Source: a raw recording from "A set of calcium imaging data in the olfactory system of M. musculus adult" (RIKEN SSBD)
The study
In vivo two-photon GCaMP imaging of the adult mouse olfactory system (sensory neuron cell bodies, their axon terminals in glomeruli, and mitral/tufted cells), comparing activity during nasal airflow and during odors at several dilutions.

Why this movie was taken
It is one recording of many, an odor trial with valeraldehyde 1:100 (dilution inferred from the file name) in a living, tracheotomized mouse. GCaMP3 (brighter when calcium rises) is in mitral/tufted cells; that these are dendrites in glomeruli is inferred. Artificial sniffing, one cycle per 0.6 s (inferred). Both panels show the same 509 x 509 µm field, 1.99 µm per pixel. Left: fluorescence, fixed contrast, gamma 0.8, lightly smoothed. Right: dF/F against the mean of 48-53 s, 4 µm blur, detector offset not subtracted: black no change, red +30%, yellow +80%, white +150% or more, blue -25%, cyan -50%. 88 frames, 0.429 s apart (3-frame running mean), from 39.9 to 77.3 s of an 81 s recording. Stimulus times are not recorded; onset at about 55 s is inferred from sampled trials of this series, and the end is unknown. No motion or bleaching correction. Single sniffs cannot be resolved; fast flicker or banding may be aliasing.

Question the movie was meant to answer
Does mitral/tufted cell calcium change around the inferred odor time and, if so, where, in which direction and for how long?

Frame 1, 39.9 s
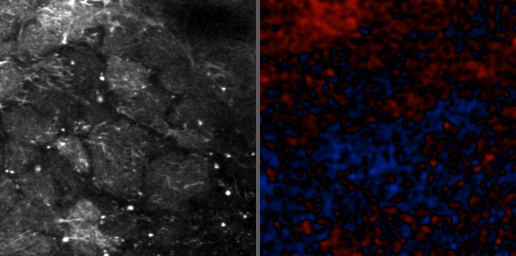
The dorsal olfactory bulb of a living mouse is being watched at its first relay, where sensory axons contact mitral and tufted cells. Each rounded patch, roughly 65-140 µm across, is probably one glomerulus, filled by GCaMP3-labelled dendritic tufts; bright filaments within and between patches look like dendritic branches. Dark seams probably hold unlabelled periglomerular cells, glia and vessels.

From other work, each glomerulus collects axons from sensory neurons expressing one receptor type. Their glutamate depolarizes the tufts and raises calcium, while local interneurons can suppress them. Airflow alone can also drive this circuit, because sensory neurons respond to mechanical force as well as odorants [PMC13116878]. Valeraldehyde, a five-carbon aldehyde, will therefore test which glomeruli are excited or inhibited on top of sniff-driven activity.

The circuit is now in its pre-odor state, about 15 s before the inferred onset. Resting fluorescence differs among glomeruli, which may reflect GCaMP3 expression or depth as much as calcium. Calcium signal is modestly above the later reference in the glomeruli at the upper left and slightly below it across the central ones. This is probably ongoing or sniff-linked fluctuation, although aliasing between scanning and sniffing could produce such broad bands. No glomerulus stands out with a strong, sharply bounded response.

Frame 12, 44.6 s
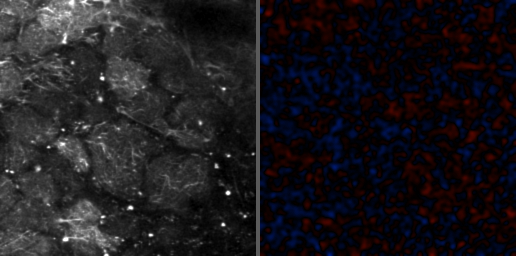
The mitral/tufted network is still in its pre-odor state, with small fluctuations around baseline and no sustained excitation. The first frame's upper-left rise and central dip had largely gone by 40.8 s, so they were a passing imbalance rather than stable differences between glomeruli.

A more local change followed. From about 41.6 to 43.8 s, GCaMP3 signal fell modestly across one glomerulus-sized area near the left edge, and by 44.6 s that patch had mostly faded. Around 41.6-42.9 s, the brightly labelled glomerulus at the bottom was slightly elevated while tissue to its left was slightly reduced. These opposite changes at the same scan level are hard to explain by row banding alone.

Dendrites sharing a glomerulus receive common sensory input and local inhibition, so their calcium can drift together. Variable airflow drive or periglomerular inhibition is therefore plausible here, though small focus shifts or residual sniff aliasing remain possible. Any odor response must exceed this wandering baseline.

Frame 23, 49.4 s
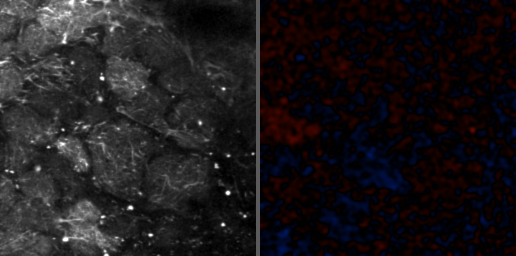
Individual glomeruli are still fluctuating around their pre-odor baseline, partly independently of one another. The left-edge glomerulus dipped again at 45.5 s, recovered by about 48 s and was modestly above reference at 49.4 s, so its tuft is wandering in both directions rather than being steadily suppressed. At 46.3-46.8 s the brighter glomerulus just above it was slightly raised while it was still low. The large central glomerulus went the other way, mildly elevated at 46.8 s and slightly reduced by 49.4 s.

Glomerulus-shaped changes suggest that the dendrites in each tuft share their own drive, probably sniff-evoked sensory input balanced by periglomerular inhibition. Glomeruli differing in airflow sensitivity or sniff phase could produce such opposite swings, but aliased sniff responses could too. The quiet at 48.5 s is partly expected, because the reference window has begun. Nothing is strong or sustained, so this spontaneous range is what an odor response must exceed.

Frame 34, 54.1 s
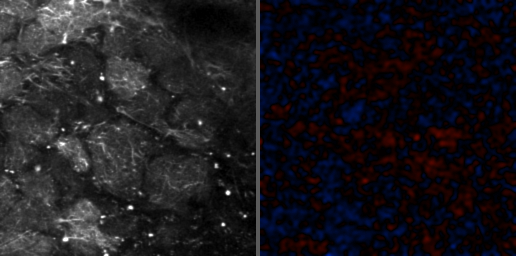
The mitral/tufted network stays at its pre-odor baseline up to about a second before the inferred onset, with no glomerulus holding a clear rise or fall. The left-edge tuft's increase at 49.4 s had already reversed to slightly below reference by 50.2 s. The bright upper-central glomerulus was slightly low at 50.2 s, high at 51.1 s and low again at 51.9 s, and the bottom glomerulus rose and then dipped between 50.2 and 52.4 s.

The upper-central tuft's quick reversals fit sniff-locked calcium sampled too slowly: 0.6 s sniffs scanned every 0.429 s would alias to a beat of roughly 1.5 s, and its swings recur at about that interval. That would still mean the tuft is following airflow, but not that its mean activity is changing, and frame averaging must hide most of the real sniff-by-sniff swing. The left-edge tuft wanders over several seconds, too slowly for this beat, so slow drift in its own drive remains the better reading there.

Weak elevation across the central and right-central glomeruli at 53.2-54.1 s is no larger than earlier fluctuations, so it is not evidence that odor has arrived.

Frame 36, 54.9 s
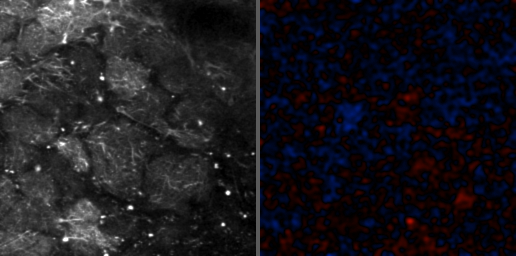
The mitral/tufted network has not yet shown a clear odor response, although 54.9 s is about the inferred onset. The weak elevation across the central glomeruli has mostly faded, and only part of the right-central tuft stays slightly raised. That partial reversal supports baseline fluctuation rather than the leading edge of odor excitation.

The steadiest change is a modest fall in GCaMP3 signal in a dim patch about 50 µm wide, below and to the left of the bright upper-central glomerulus. It was already present at 54.1 s and has deepened slightly. Local inhibition of a weakly labelled tuft or a pause in its sensory drive could cause this, but the frame averaging overlaps and it began before the expected odor time.

A small rise is growing at the lower-right margin of the right-central glomerulus, with another in the dark tissue below. Both are too small and brief to call odor-evoked; whether they spread or persist will decide.

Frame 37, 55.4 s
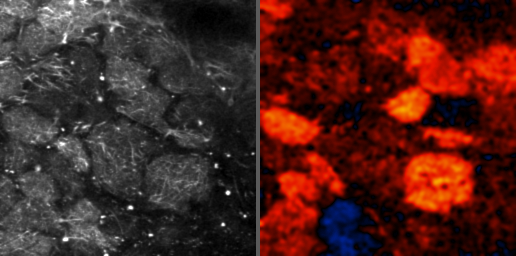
Valeraldehyde has very probably reached the nose: within about one frame, the mitral/tufted network goes from wandering baseline to a patterned response far beyond earlier fluctuations. GCaMP3 signal rises by roughly 30-45% across whole tufts, most strongly in the right-central glomerulus, the smaller one below the bright upper-central glomerulus, and one near the left edge, with several upper-right and lower-left tufts close behind. Sharp borders suggest shared drive from sensory axons whose receptor type binds the odor, releasing glutamate onto each tuft.

The bright bottom glomerulus instead drops by about 8%, while the large central and bright upper-central ones rise by only about 10%. Such opposite, bounded changes argue against focus or illumination shifts. Periglomerular or short-axon interneurons recruited by active neighbours could inhibit the bottom tuft. Loss of its own sensory drive is at least as likely, because in other mouse work suppressed mitral/tufted calcium was nearly always matched by reduced glutamate in the same glomerulus [PMC8059884].

The dim patch falling at 54.9 s is back near baseline, so it was not the start of suppression. Frame averaging probably understates the speed and size of this onset.

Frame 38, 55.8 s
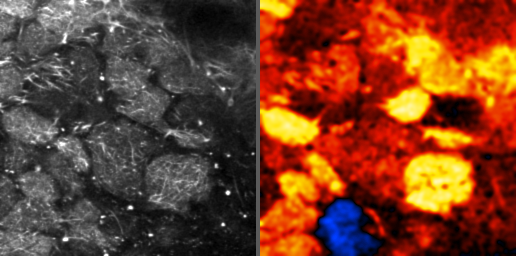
Valeraldehyde's pattern is strengthening rather than moving: the tufts already excited are now much more active, and weakly responding ones have grown. GCaMP3 signal has reached roughly 80-110% above baseline in the left-edge glomerulus, the right-central one and the small one below the bright upper-central glomerulus. Repeated sniffs could be adding glutamate release and calcium in these tufts, but frame averaging would also spread one abrupt step into such a ramp.

The large central glomerulus and the dim upper-left one now rise by about 25-40%, probably through weaker receptor activation or lateral excitation, although out-of-focus light may contribute. The dim glomerulus at right stays near baseline, so recruitment remains selective.

The bottom tuft has fallen further to about -15%. A thin curved process along its right side brightens, perhaps a dendrite serving another glomerulus. Suppression deepening alongside excitation fits either interneuron inhibition or an odor-triggered loss of this tuft's sensory input; the shared timing does not separate them.

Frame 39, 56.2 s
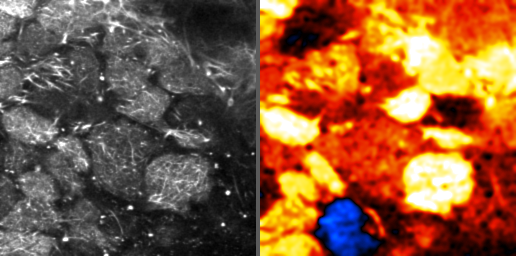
Valeraldehyde excitation is still building, but glomeruli now differ in timing as well as direction. GCaMP3 signal has reached roughly 120-150% above baseline in the left-edge, right-central and small upper-central responders. Their near-even climb over three frames is what three-frame averaging would make of one abrupt step, so it need not mean that sniffs are summating.

The upper-left glomerulus crossed by bright dendrites lagged: it has roughly doubled its response, to about 60%, and its climb is too gradual to be one averaged step. The large central one moved from about 25% to 37%, an earlier and smaller response. Weaker receptor binding, or slower spread of excitation among mitral and tufted cells, could delay the lagging tuft.

The tuft just above it behaves differently. It rose by only about 14% at 55.8 s, part of which may be scattered light from its neighbours, and is already slipping back, with its lower margin now at baseline. This early reversal hints at a second suppressed tuft, but it must persist to count. The bottom tuft is levelling off near -20%, so its drop was mostly complete within about a second. Local inhibition or a fall in sensory drive could cause both decreases.

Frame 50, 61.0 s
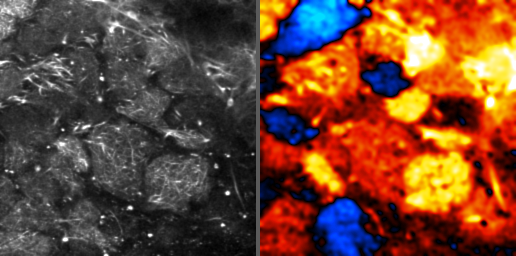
Valeraldehyde's response is splitting into distinct time courses. The right-central tuft peaks near 140% at about 57 s and then declines steadily to about 80% by 61 s, so odor drive probably continues. The left-edge tuft, almost as strong at 57.1 s, collapses to about 30% by 58.8 s, crosses baseline near 60 s and lies around -10% by 61.0 s; lower-left responders lose most of their signal too, without clear undershoot. A thin process beside the right-central glomerulus instead rises slowly, reaching about 70% only near 60 s.

Falling below baseline suggests the left-edge tuft lost some of its pre-odor, probably sniff-driven, calcium too, not just its odor response. Strongly activated sensory axons may have adapted or entered depolarization block, or GABA from periglomerular cells may be shutting down their release and the tuft itself; these frames cannot separate these.

The upper-left dip I called tentative is real: it spreads across the tuft and deepens to roughly -40% in its core by 59 s. The bright upper-central glomerulus, briefly raised by almost 30% at 56.7 s, slides to about -7% by 61.0 s, while the bottom tuft stays suppressed. These staggered onsets suggest slowly building inhibition or sensory fatigue alongside the fast suppression at onset.

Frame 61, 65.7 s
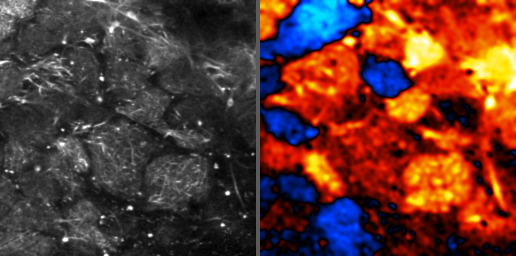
Valeraldehyde's response has entered a slow, uneven decline, with no abrupt change to mark the odor ending. The right-central tuft eases from about 80% to 55% above baseline, and the large central one from roughly 30% to 20%. The strongest upper-right responders still hold around 90-110%.

Inhibition or fatigue is still reaching new glomeruli. At lower left, the corner region slides from about 20-25% to near baseline. The patch just above it, still slightly raised at 61.0 s, becomes a bounded area at about -8%: the undershoot missing there earlier. The upper-central tuft roughly doubles its suppression, from about -7% to -16%. An elongated responder beside the lower-left patch stays strongly active, so the loss is glomerulus-specific. Receptor-type-dependent adaptation or local GABA release could explain that, but falling odor concentration would also silence low-affinity inputs first. In other mouse work, responses habituated by prolonged odor recovered fully when the sensory axons were stimulated directly, which favors fatigue in the nose [PMC4585128].

The left-edge, upper-left and bottom tufts barely change. Bleaching or focus drift may add to the decline, but a uniform loss would have deepened these too. Suppression outlasting the weakening of excitation suggests it does not simply scale with neighbours' activity.

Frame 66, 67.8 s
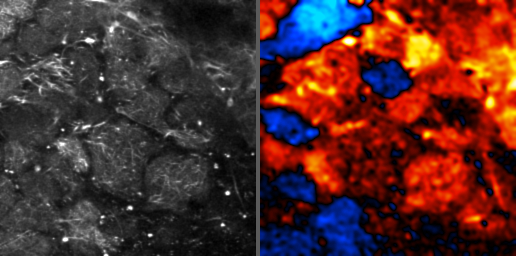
Valeraldehyde drive is probably now being withdrawn: after holding fairly steady until about 66.6 s, excited tufts fall together from about 67.0 s, much faster than the earlier slow decline. GCaMP3 signal drops from roughly 46% to 29% above baseline in the right-central glomerulus and from about 63% to 30% in the small upper-central one. The elongated lower-left responder and strongest upper-right ones weaken too. Such synchrony across glomeruli with different histories points to a shared cause, most simply odor clearing from the nose, although the stimulus end is not recorded.

The suppressed upper-central tuft, which touched -18% at 67.4 s, is already back to -10%, and the bottom tuft begins to lift as well. These rises argue against uniform dimming and suggest that their suppression partly depends on ongoing odor. Recovery is not general: the upper-left tuft stays near -40%, the left-edge tuft barely changes, and the lower-left corner tuft slips below baseline to about -10%. Slow inhibition or sensory fatigue, unmasked as excitation fades, could explain that late undershoot.

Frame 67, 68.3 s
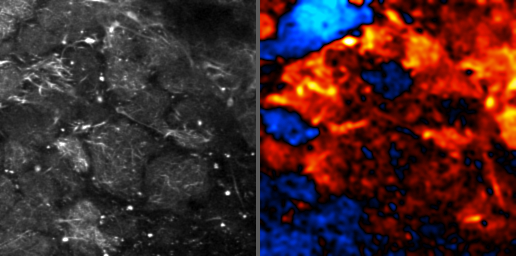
The excited tufts are losing their drive quickly but not uniformly, which strengthens the case for odor withdrawal. The right-central glomerulus falls from about 30% to 10% above baseline, and the small upper-central one from about 30% to 10%. Both have thus shed most of their remaining response in about a second. GCaMP3's own decay and frame averaging would slow the apparent fall, so glutamate release onto these tufts probably stopped more abruptly.

The strongest upper-right tuft and the elongated lower-left responder weaken but remain raised. Meanwhile, the filament bundles at the left and beside the right-central glomerulus barely change. These dendrites probably belong to cells still receiving input or clearing calcium slowly, so the shared shutdown I described is incomplete.

Two suppressed tufts recover just as fast: the bottom one has gone from about -18% to -8% and the upper-central one from -18% to -5% since 67.4 s. Suppression that lifts as quickly as excitation falls must be held in place by odor itself. The upper-left tuft remains near -40%, and modest suppression widens at the lower left, so some inhibition or sensory fatigue outlasts the excitation.

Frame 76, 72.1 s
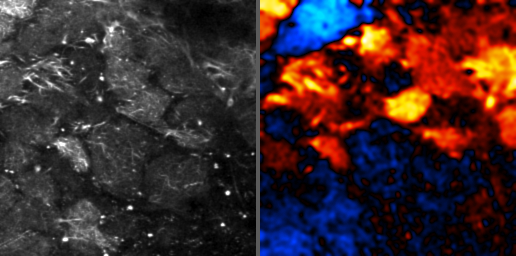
The mitral/tufted network has entered a distinct post-peak phase in which several tufts are re-excited while others sink below baseline. The small upper-central glomerulus, which had just lost most of its odor response, climbs from about 10% to 30% above baseline by 69.1 s and 70% by 70.9 s, then plateaus. The far upper-left corner tuft rebounds from about 13% to nearly 90%, a patch just above the upper-central glomerulus from 54% to over 80%, and the far upper-right tuft from about 40% to 60%. These look like OFF responses, which other work has found in juxtaglomerular neurons of the mouse bulb [PMC3578271]. Falling odor may release the tufts from inhibition, or free their sensory axons from depolarization block. The movie cannot separate these.

The large central glomerulus instead drifts to about -5%, and the lower-left corner deepens to about -17%, perhaps slow inhibition or fatigue outlasting excitation. The left-edge and upper-central suppressed tufts return to about baseline and the bottom one pauses near -10%, but the upper-left one stays near -40%. Persistent signal in the upper-right tuft and the left filaments shows that odor withdrawal, if complete, has not reset the circuit.

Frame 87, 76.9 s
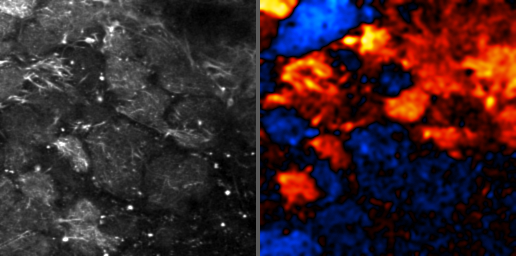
Late rebound excitation now recruits another tuft while an earlier one subsides. A dim lower-left glomerulus, near baseline at 72.1 s, brightens as a bounded whole to about 10% by 74 s and 30-35% by 76.9 s, and its neighbours do not rise comparably with it. Its signal had turned upward from a trough near -10% at about 71 s, roughly 4 s after the probable odor withdrawal, so lingering valeraldehyde is an unlikely direct cause. Release from GABAergic inhibition or recovery of its sensory axons, letting sniff-driven input return, could explain it; focus drift would hardly spare its neighbours.

The small upper-central tuft holds near 70% until about 74 s, then falls to roughly 45%, so its OFF response is transient, whereas the far upper-left corner tuft still holds above 80%: each glomerulus keeps its own clock.

The upper-left tuft finally eases from about -40% toward -30%, while the left-edge tuft edges just above baseline near 73 s and slips back to about -10%. The large central tuft stays low and the upper-right responders fade only slowly, leaving the circuit away from its pre-odor state.

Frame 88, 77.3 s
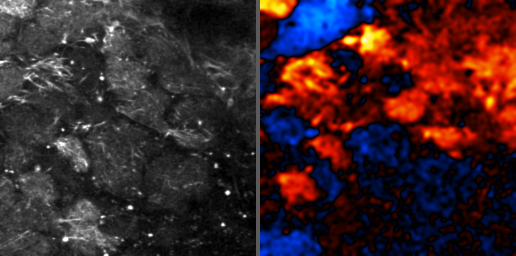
The mitral/tufted network is largely holding its late pattern as the movie ends. The small upper-central tuft's OFF response eases to about 35%, while the lower-left rebound tuft stays near 30% without climbing further. The suppressed tuft just above the first and the bright bottom glomerulus move to about baseline, but steps this small over one overlapping frame are within the wander seen before odor. The upper-left tuft pauses near -30%, within a recovery that has run steadily since about 71 s and is still far from complete.

Calcium therefore did change around the inferred odor time, in both directions and glomerulus by glomerulus, and some changes last at least 22 s after onset. Slow inhibition or sensory fatigue may sustain the suppressed tufts, while persistent input or slow calcium clearance may sustain the raised upper-right ones. Bleaching or focus drift could contribute to the mild late decreases, but not to these sharply bounded opposites.

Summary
Each glomerulus gathers sensory axons of one receptor type onto the dendritic tufts of mitral and tufted cells. Sensory glutamate excites the tufts, and local interneurons can suppress them. From 39.9 to 54.9 s, GCaMP3 signal only wandered around baseline, probably with airflow-driven activity and sampling beats.

At 55.4 s valeraldehyde very probably reached the nose: many tufts rose together, the strongest by about 120-150% at 56.2 s, while the bottom tuft fell to about -20% within a second or so. The left-edge tuft then collapsed from strong excitation to about -10% by 61.0 s, and the upper-left tuft, after a small early rise, sank to about -40%. The right-central tuft declined but stayed active until about 66.6 s.

Excitation fell quickly from 67.0 to 68.3 s, probably because odor was withdrawn, and the bottom and upper-central tufts recovered much of their suppression equally fast. Several tufts were then re-excited, the small upper-central one reaching about 70% at 71-74 s, and a lower-left tuft followed by 76.9 s. At 77.3 s the upper-left tuft was recovering but still near -30%, so the circuit had not reset.

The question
Calcium changed around the inferred odor time, glomerulus by glomerulus and in both directions. The 54.9 and 56.2 s frames show the onset, with sharply bounded increases beside a decrease. The 68.3 s frame shows most excitation fading while some suppression persists, and 77.3 s shows changes lasting at least 22 s.

The movie answers where and in which direction clearly, but duration only partly: several responses outlast it and odor offset is inferred. Two further valeraldehyde trials of the same field repeat the pattern, with onset, fast fall and rebounds at nearly the same times, so it is stimulus-locked rather than chance. Without stimulus times and a blank trial, valeraldehyde itself is still not proven as the cause. Drift or bleaching may affect mild late decreases, and the uncorrected detector offset makes percentages approximate.

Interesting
1. The left-edge tuft inverted from about 130% to about -10% within roughly 4 s. The collapse recurs in both other trials but is slower there, so it varies with trial. Sensory axons may adapt or enter depolarization block, or GABA may silence them. The inversion is secure; its cause is not. In other mouse work, suppressed mitral/tufted calcium usually came with reduced glutamate [PMC8059884], which favors loss of sensory drive. Imaging axon calcium and glutamate release across dilutions, with and without GABA receptor blockers, would separate these.

2. Re-excitation came at different times. The lower-left tuft is excited at 56.2 s, suppressed at 68.3 s and raised again at 77.3 s, and it rebounds at the same time in the other trials. Release from inhibition or axon recovery could explain this. I am confident of the sequence, less so that it is an OFF response. Varying odor duration, with measured odor concentration and stopped airflow, would test it.

3. Filament bundles at the left stayed bright after nearby tufts faded, holding near 35%. Some cells may keep receiving input or clear calcium slowly. The same level recurs in the other trials, which makes a chance focus shift unlikely, but a repeated odor-linked shift is not excluded, so confidence is moderate. Sparse labelling with volumetric imaging and a calcium-insensitive marker would tell.

